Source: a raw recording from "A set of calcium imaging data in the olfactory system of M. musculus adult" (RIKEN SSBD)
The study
In vivo two-photon GCaMP imaging of the adult mouse olfactory system, from sensory neurons to mitral/tufted cells, comparing activity during nasal airflow and during odors at several dilutions. Narrow strips were scanned at about 28 Hz to follow single sniff cycles.

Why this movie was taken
It is one trial of a series that also includes increased nasal airflow. The odor, benzaldehyde 1:2000, is inferred from the file label; the imaged structures, glomeruli with mitral/tufted cell dendrites, are also inferred. GCaMP (variant not recorded) brightens when calcium rises. Artificial sniffing, one cycle per 0.6 s (inferred). Both panels show the same 485 x 24 µm strip, 0.66 µm per pixel. Top, gray: lightly smoothed fluorescence. Bottom: dF/F against the mean of 36-41 s, 4 µm blur; black no change, red +30%, yellow +80%, white +150% or more, blue -25%, cyan -50%. 267 frames, 0.105 s apart, each the mean of 3 scans, cover 36.0-63.9 s of a 70 s recording. Stimulus times are not recorded; onset near 43 s is inferred from sampled trials of the series. No motion or bleaching correction; no breathing trace.

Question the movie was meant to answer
Does the calcium signal along the strip change around the odor period, where and when, and does it follow the sniff cycle?

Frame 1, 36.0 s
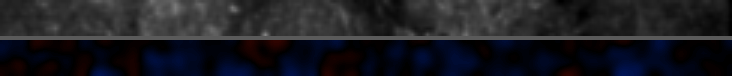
The strip probably crosses several glomeruli of the olfactory bulb, where sensory axons carrying the same odorant receptor converge and release glutamate onto the apical dendritic tufts of mitral and tufted cells. GCaMP, presumably in those tufts, reports the calcium that enters as they depolarize. The resting fluorescence fits this layout: broad patches of mottled neuropil, tens of micrometers across, are separated by darker gaps that may be glomerular borders or blood vessels.

From other work, many sensory neurons also respond to the mechanical force of airflow, so each sniff can drive the tufts even without odor, while periglomerular and short-axon cells inhibit them and shape their timing. An odor adds input to the glomeruli whose receptors bind it and may suppress others through lateral inhibition. Here the test is whether benzaldehyde changes tuft calcium, in which glomeruli, and whether it is locked to the 0.6 s artificial sniff.

At 36.0 s the tufts are near baseline. Weak rises and dips of calcium signal lie scattered over a few micrometers each, and no glomerulus-sized patch changes as a whole. This could be photon noise or slight ongoing activity, and a single frame cannot reveal a sniff rhythm.

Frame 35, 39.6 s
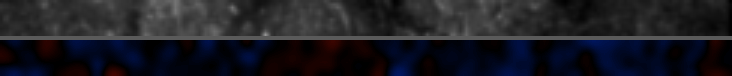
Glomeruli in the outer half of the strip already follow the artificial sniff, before any odor is expected. The third patch beyond the brightest one, a narrow structure past it and the strip's far end rise and fall together every 0.6 s by about 2-4% either side of their mean. Tissue movement is an unlikely source, because the structure does not shift at this rhythm, and an increase in nasal airflow in a companion trial of the same strip drives these regions most strongly. Mechanically sensitive sensory axons therefore probably depolarize their tufts on each inhalation.

The brightest glomerulus and its neighbor on that side show no such rhythm. The brightest rises by only about 4% at 38.9 s, and its neighbor's change at 39.6 s is no larger than noise. Even at rest, then, glomeruli differ: some receive sniff-driven airflow input, while others stay almost silent, perhaps because their sensory neurons respond weakly to airflow or because local inhibition cancels the drive.

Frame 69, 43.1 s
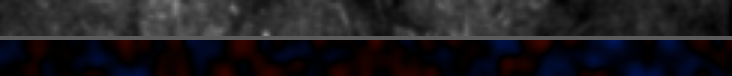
The brightest glomerulus produces a weak calcium transient of its own before the expected odor onset, while other regions keep following the sniff. Between about 41.1 and 42.2 s its tufts rise by 3-7% on average, most strongly near one border, and by 42.5 s they are back at baseline. Filling most of one glomerulus and fading over about a second suggests a small burst of tuft depolarization, with GCaMP's slow decay probably stretching the tail. The resting structure stays in place, which makes sideways tissue movement less likely, though a small focus shift remains possible.

This glomerulus shows no 0.6 s rhythm at rest, so the transient is better explained by irregular spontaneous input than by a fixed response to each sniff. The third region, the narrow structure and the far end still pulse every 0.6 s by 2-4%, as expected of airflow-driven input. At 43.1 s no glomerulus shows a clear odor response: either benzaldehyde has not yet arrived or its effect is still too weak to see.

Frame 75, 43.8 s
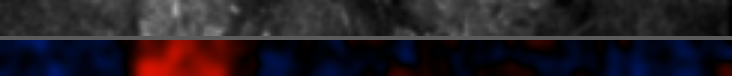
The brightest glomerulus has just been driven hard: its tuft calcium goes from baseline at 43.7 s to roughly 20-25% above it at 43.8 s, within about 0.1 s. The rise covers nearly the whole glomerulus, about 65 µm wide, and stops sharply at its borders. So abrupt and shared a rise suggests that many tufts depolarized together, probably from a synchronous volley of sensory axon input amplified by coupling between the tufts. The resting structure brightens without shifting, which argues against sideways movement.

The timing fits benzaldehyde arriving on an inhalation. The rise is already about three times the transient at 41.3 s, and it comes from a glomerulus that did not follow the sniff before. An airflow step is a weaker explanation: in a companion trial, increased airflow raised this glomerulus by less than 20% and other regions far more, whereas here they stay at rest.

The third region rose faintly at 43.3-43.6 s and faded before this event, one more pulse of its resting 0.6 s rhythm. The weak dips beside the active glomerulus began before its rise, so they are poor evidence that it inhibits its neighbor.

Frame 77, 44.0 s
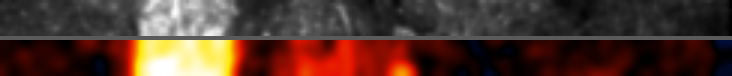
Benzaldehyde now very probably drives the bulb: the first glomerulus keeps climbing, and a second joins it about 0.2 s later. Tuft calcium in the first goes from roughly 25% above baseline to about 80% at 43.9 s, then beyond 100%, reaching about 150% in part of it at 44.0 s. This is more than fifteen times the 41.3 s transient and several times what increased airflow evokes here in a companion trial, so neither another spontaneous burst nor airflow alone is likely. Its borders stay sharp, as expected if one receptor's axons drive one set of tufts.

The neighboring glomerulus is still near baseline at 43.9 s but rises unevenly to about 25-30% at 44.0 s. A compact structure beyond it, at the near edge of the third region, rises more, to about 45% on average; it could be a periglomerular cell or a dendrite. The neighbor's delay could reflect lower receptor affinity, so that more odor must accumulate during the inhalation, or early local inhibition. Its rise shows no net suppression at this moment.

Fainter rises elsewhere may be weak input or out-of-focus fluorescence.

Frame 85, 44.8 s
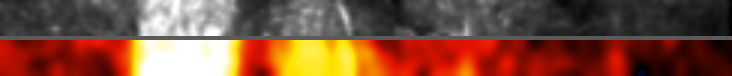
Benzaldehyde recruits glomeruli in sequence. The first keeps its strong response, the second climbs from about 30% at 44.0 s to well over 100% in its core at 44.3 s, and a third, broad region beyond it jumps from about 10% at 44.1 s to 55% by 44.4 s. A thin vertical process there, probably a dendrite, rises to over 80%. Lower receptor affinity may delay the later glomeruli. The third region also responds to airflow in a companion trial, so a brief flow change at odor delivery could add to its rise.

Their time courses differ too. The third falls to about 25% by 44.8 s and the second to about 70% by 44.7 s, while the first stays beyond the scale's 150% limit. Inhibition from periglomerular and short-axon cells, or input ending with the inhalation, could cut the weaker responses short.

The odor response now starts to show the sniff: the first glomerulus pauses at 44.1-44.3 s and climbs to a new crest at 44.6 s, and the second crests again at 44.9 s, 0.6 s after its first peak. The dim region beside the first glomerulus rises weakly from 44.0 s, reaching about 17-19% by 44.7 s, perhaps from weak input or out-of-focus fluorescence.

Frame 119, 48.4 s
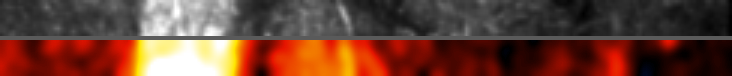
The bulb shifts from a broad onset response to a narrower sustained one that follows the sniff. The first glomerulus stays near or beyond 150% and crests about every 0.6 s, six or more times in a row, so each inhalation probably brings fresh benzaldehyde. Its average declines only about a tenth by 48.4 s. The third region drops to about 10% by 45.4 s, and its vertical process fades with it.

The second glomerulus falls from about 80% to 25% by 45.8-46.5 s, then recovers to swings of roughly 33-62%, also every 0.6 s. The recovery holds when averaged over whole sniffs, so it is real. Adapting and facilitating input across successive inhalations is known for glutamate release onto these tufts [PMC8059884]; presynaptic or periglomerular inhibition could contribute.

A thin oblique process at the second glomerulus's far side, whose shape favors a dendrite over a periglomerular cell body, keeps about 70% until 46.6 s while the surrounding tufts weaken, then eases to 55-60%. In a companion trial, increased airflow drives this process to 40-50% but barely touches the tufts beside it. It therefore probably receives separate, airflow-sensitive input.

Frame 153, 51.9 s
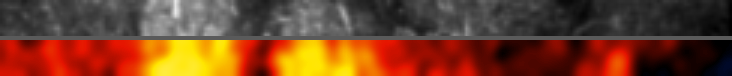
Benzaldehyde's drive is being rebalanced between the two strongest glomeruli, and both now pulse clearly with the sniff. The first loses tuft calcium steadily, from about 140% to 90% averaged over whole sniffs, and swings by about 30-40 points on each 0.6 s cycle. The second climbs from about 45% to 65%, with crests near 75-80%. Its oblique dendrite also recovers, from about 55% to 65%.

The two glomeruli pulse nearly in antiphase: the second crests about 0.4 s after the first, or 0.2 s before its next crest. Such stable, glomerulus-specific timing could come from different receptor affinities or from local inhibition.

The first glomerulus's decline over more than 3 s is too slow to be GCaMP decay alone, so its input is probably waning through receptor adaptation or presynaptic inhibition. The opposite rise argues against bleaching or a simple loss of odor. Weaker lateral inhibition from the first could release the second, but facilitating sensory input would look the same.

The third region stays weak, while a narrow, more distant structure pulses every 0.6 s with crests growing from about 26% to 34%.

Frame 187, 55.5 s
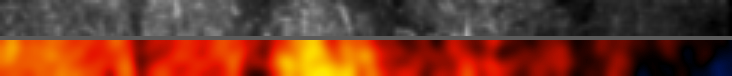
The bulb's response to benzaldehyde keeps moving away from the glomerulus that led it. The first glomerulus declines smoothly, from about 70% averaged over whole sniffs near 52.5 s to 50% a second later and under 30% by 55.5 s, while still swinging by 15-35 points every 0.6 s. The fall is gradual from sniff to sniff, so its input is probably waning through adaptation or presynaptic inhibition rather than stopping at once.

The dim region beside it instead rises from about 25% to 40% between 51.9 and 52.6 s, then to 45-50% by 54.4 s, with little sniff rhythm. Rising as its bright neighbor fades, it is not simply collecting that neighbor's out-of-focus light, which weakens one earlier explanation. Release from lateral inhibition or delayed input could produce this. An odor-off response fits less well, since the companion airflow stimulus, probably timed alike, lasted until about 55.8 s.

The second glomerulus holds steady near 75% on average, swinging between about 55% and 85-90% on every sniff, and is now the strongest. Its persistence means that a common loss of input cannot by itself explain the pattern. The narrow distant structure weakens but still pulses.

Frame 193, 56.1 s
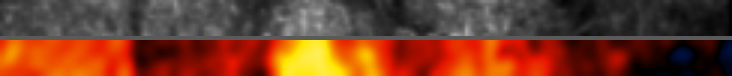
The sniff rhythm of the two strongest glomeruli is interrupted. The second climbs from about 55% at 55.4 s to 85% at 55.7 s, 90-100% in its core, which is its usual rise on a sniff. It then holds there through 56.1 s, when its regular trough was due. The first glomerulus falls from about 30% to 10-15% by 56.0 s and skips the crest expected near 55.9 s, after some 18 regularly spaced cycles.

Such a joint break suggests that the inhaled stimulus has changed. In a companion trial of this strip, the effect of increased airflow ends at about 55.8 s, so the odor may be switched off around now; no stimulus record confirms it. Missing input with GCaMP decay would explain the first glomerulus's fall, though active inhibition remains possible. Its sharp border with the dim region, which eases only slightly to about 40%, shows the loss is confined to one glomerulus.

The third region is brighter than a second earlier and reaches about 30-35% on its latest crest, so weak input there is strengthening as the first glomerulus goes quiet.

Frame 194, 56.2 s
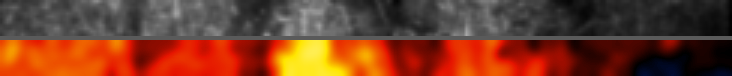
The first glomerulus is re-excited: its tuft calcium jumps from about 10-15% to roughly 30% above baseline within 0.1 s, higher in places. The rise again fills most of the glomerulus, though the tufts along its upper border with the dim region lag. Its resting structure brightens without shifting, so a new synchronous volley from its sensory axons is more likely than movement.

Its previous crest was at 55.3 s, so about 0.9 s passed before this rise began, longer than one 0.6 s sniff: one pulse was skipped and the rhythm is restarting. If the odor has just been switched off, a fresh volley now could come from falling odor concentration relieving adaptation or inhibition, from odor lingering in the nose, or from airflow. Airflow alone is the weakest of these, because this glomerulus showed no sniff rhythm before the odor.

The second glomerulus stays near 80%, 90-100% in its core, and the dim region near 40%, so the volley is selective and has not yet visibly inhibited either.

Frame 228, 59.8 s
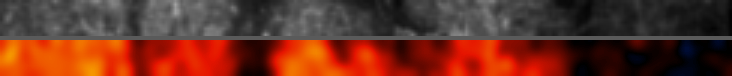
The first glomerulus rebounds while the second loses its sniff rhythm. Averaged over whole sniffs, the first returns from about 30% to nearly 50% at 57-58 s, then eases to about 40% by 59 s. It pulses between roughly 30% and 60% every 0.6 s, cresting about 0.15 s earlier in the cycle than during the strong response. So regular a pulse shows renewed sniff-locked input; odor concentration falling after the probable end of delivery could relieve adaptation, or lingering odor could keep driving it.

The second falls from about 70% to 45% and its pulses shrink to a few percent, so its input has largely lost its sniff structure. The oblique dendrite falls from about 45% to 28% within a second.

The third region varies sharply: it reaches about 40% at 57.4 s, sinks to 10% at 58.0 s, then pulses between about 17% and 34% every 0.6 s. Its sharp outer border suggests a glomerulus with variable input near threshold. The dim region holds mostly near 45-55% with little rhythm; a general loss of input or bleaching would not spare it.

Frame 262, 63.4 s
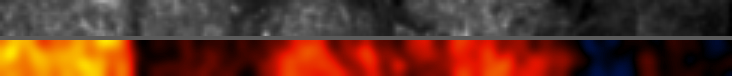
The first glomerulus returns almost to baseline in ever smaller sniff-locked pulses, leaving the initially dim region beside it as the most active. Crests in the first fall from about 45% at 60.0 s to 34% at 60.6 s, 22% near 61.2 and 61.8 s and 15% at 62.5 s, still about 0.6 s apart, and its average ends below 10%. Waning sensory input on each inhalation, such as lingering odor being cleared, fits this better than a single stop followed by GCaMP decay.

The dim region varies between about 45 and 60%, more in places, and ends near its highest level with almost no sniff rhythm. Because it climbs after 61.6 s while the first is already low, release from that neighbor's inhibition is a weaker explanation than its own drive: lingering benzaldehyde, airflow or an odor-off response. The sharp border between them argues against a uniform drift.

The second eases from about 40% to 30% with only small pulses. The third averages a little under 20% and pulses between about 12% and 28% every 0.6 s, with the timing it had before the odor, so airflow-driven input probably dominates there again.

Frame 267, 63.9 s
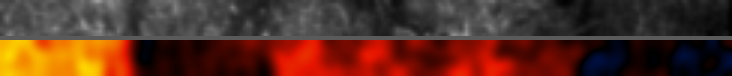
The glomeruli settle further toward rest, and only weak sniff-driven pulses remain. These consecutive views span about 0.5 s, most of one sniff, and the first glomerulus stays within about 10% of baseline with a faint crest at most, nothing like its abrupt rise at 56.2 s.

The third region falls from about 26% at 63.4 s to 15% by 63.6-63.7 s, mostly on its far side, and then recovers slightly. This is the falling side of another 0.6 s pulse rather than a lasting loss. The second eases from about 34% to 25-28%, which declining input with GCaMP decay would explain.

The initially dim region dips slightly and returns to about 60-65%, close to frame-to-frame flicker, so its drive looks sustained rather than strongly pulsed; slow calcium clearance could hide faster pulses there.

Overall, calcium changed strongly around the probable odor period, in a different sequence in each glomerulus. The signal does follow the sniff: airflow-sensitive regions pulse every 0.6 s even before the odor, and benzaldehyde adds pulses in the first and second glomeruli, each with its own timing.

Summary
Sensory axons carrying one odorant receptor converge on a glomerulus and excite the tufts of its mitral and tufted cells, while local interneurons shape the response. GCaMP, presumably in the tufts, reports the resulting calcium. From 36.0 to 43.7 s the third region and the strip's far end pulsed by 2-4% every 0.6 s, while the two glomeruli that later led stayed near baseline, apart from a 7% transient at 41.3 s in the first. At 43.8 s this glomerulus, about 65 µm wide, rose abruptly within its borders and reached about 150% by 44.0 s. A second followed about 0.2 s later, and the third region by 44.3 s. The third soon weakened, while the first stayed strong until about 48 s and then declined from sniff to sniff. The second dipped by 46 s, recovered, and led from about 53 s. Both pulsed every 0.6 s, nearly in antiphase. Near 55.9 s the first skipped a pulse; it then rebounded to nearly 50% for about two seconds, while the second lost its rhythm and faded. By 63.9 s the first was near baseline, the second and third kept about 15-30%, and the initially dim region was highest, at about 60-65%. Adaptation, presynaptic inhibition and lateral inhibition could all contribute, although imaging of glutamate onto these tufts found adapting, facilitating and suppressive input, with little evidence that lateral inhibition causes suppression [PMC8059884].

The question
The movie answers yes on all points. Calcium changes around the probable odor period: the strip is near baseline at 36.0 s, one glomerulus switches on at 43.8 s, and others follow by 44.3 s. The frames at 51.9, 56.2 and 63.9 s show activity moving between glomeruli, while the far end changes little beyond a brief onset rise. The signal follows the sniff. The first glomerulus crests about every 0.6 s from 44.6 to nearly 62 s with one skipped pulse, and the second does so from about 46.8 to 55.8 s, about 0.4 s after the first. No breathing trace exists, so the rhythm matches the inferred sniff period but cannot be tied to inhalation itself. In a companion trial, increased airflow between about 43.4 and 55.8 s raised the first glomerulus by less than 20% and the second by about 6% at most, but the third region by nearly 50%. Benzaldehyde is therefore very probably the main cause in the first two, whereas airflow drives the resting pulses elsewhere. The odor's own start and end remain unrecorded.

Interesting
First, the initially dim region becomes most active as its neighbor falls silent. Its rise began near 52 s, about 4 s before the probable end of the odor, which favors delayed input or release from inhibition over an odor-off response alone. I am confident of the rise, though its low baseline and the detector offset make its size uncertain, and unsure of the cause. Varying odor duration, and imaging with GABA receptors blocked, would separate these.

Second, the two leading glomeruli pulse in antiphase during the response, and near 55.9 s the first restarts its rhythm about 0.15 s earlier in the cycle as the second loses its own. I am confident of the timing. It could reflect receptor affinity and falling odor concentration, or inhibition between them. Silencing short-axon cells, or imaging axon terminals and tufts together with a breathing trace, would test it.

Third, a thin oblique process, probably a dendrite, holds about 70% until 46.6 s while tufts around it weaken. Increased airflow alone drives it to 40-50% while the second glomerulus hardly responds, so it probably belongs to a cell with separate, airflow-sensitive input. My confidence is moderate, because focus could contribute. Sparse labeling with volumetric imaging over repeated trials would identify it.

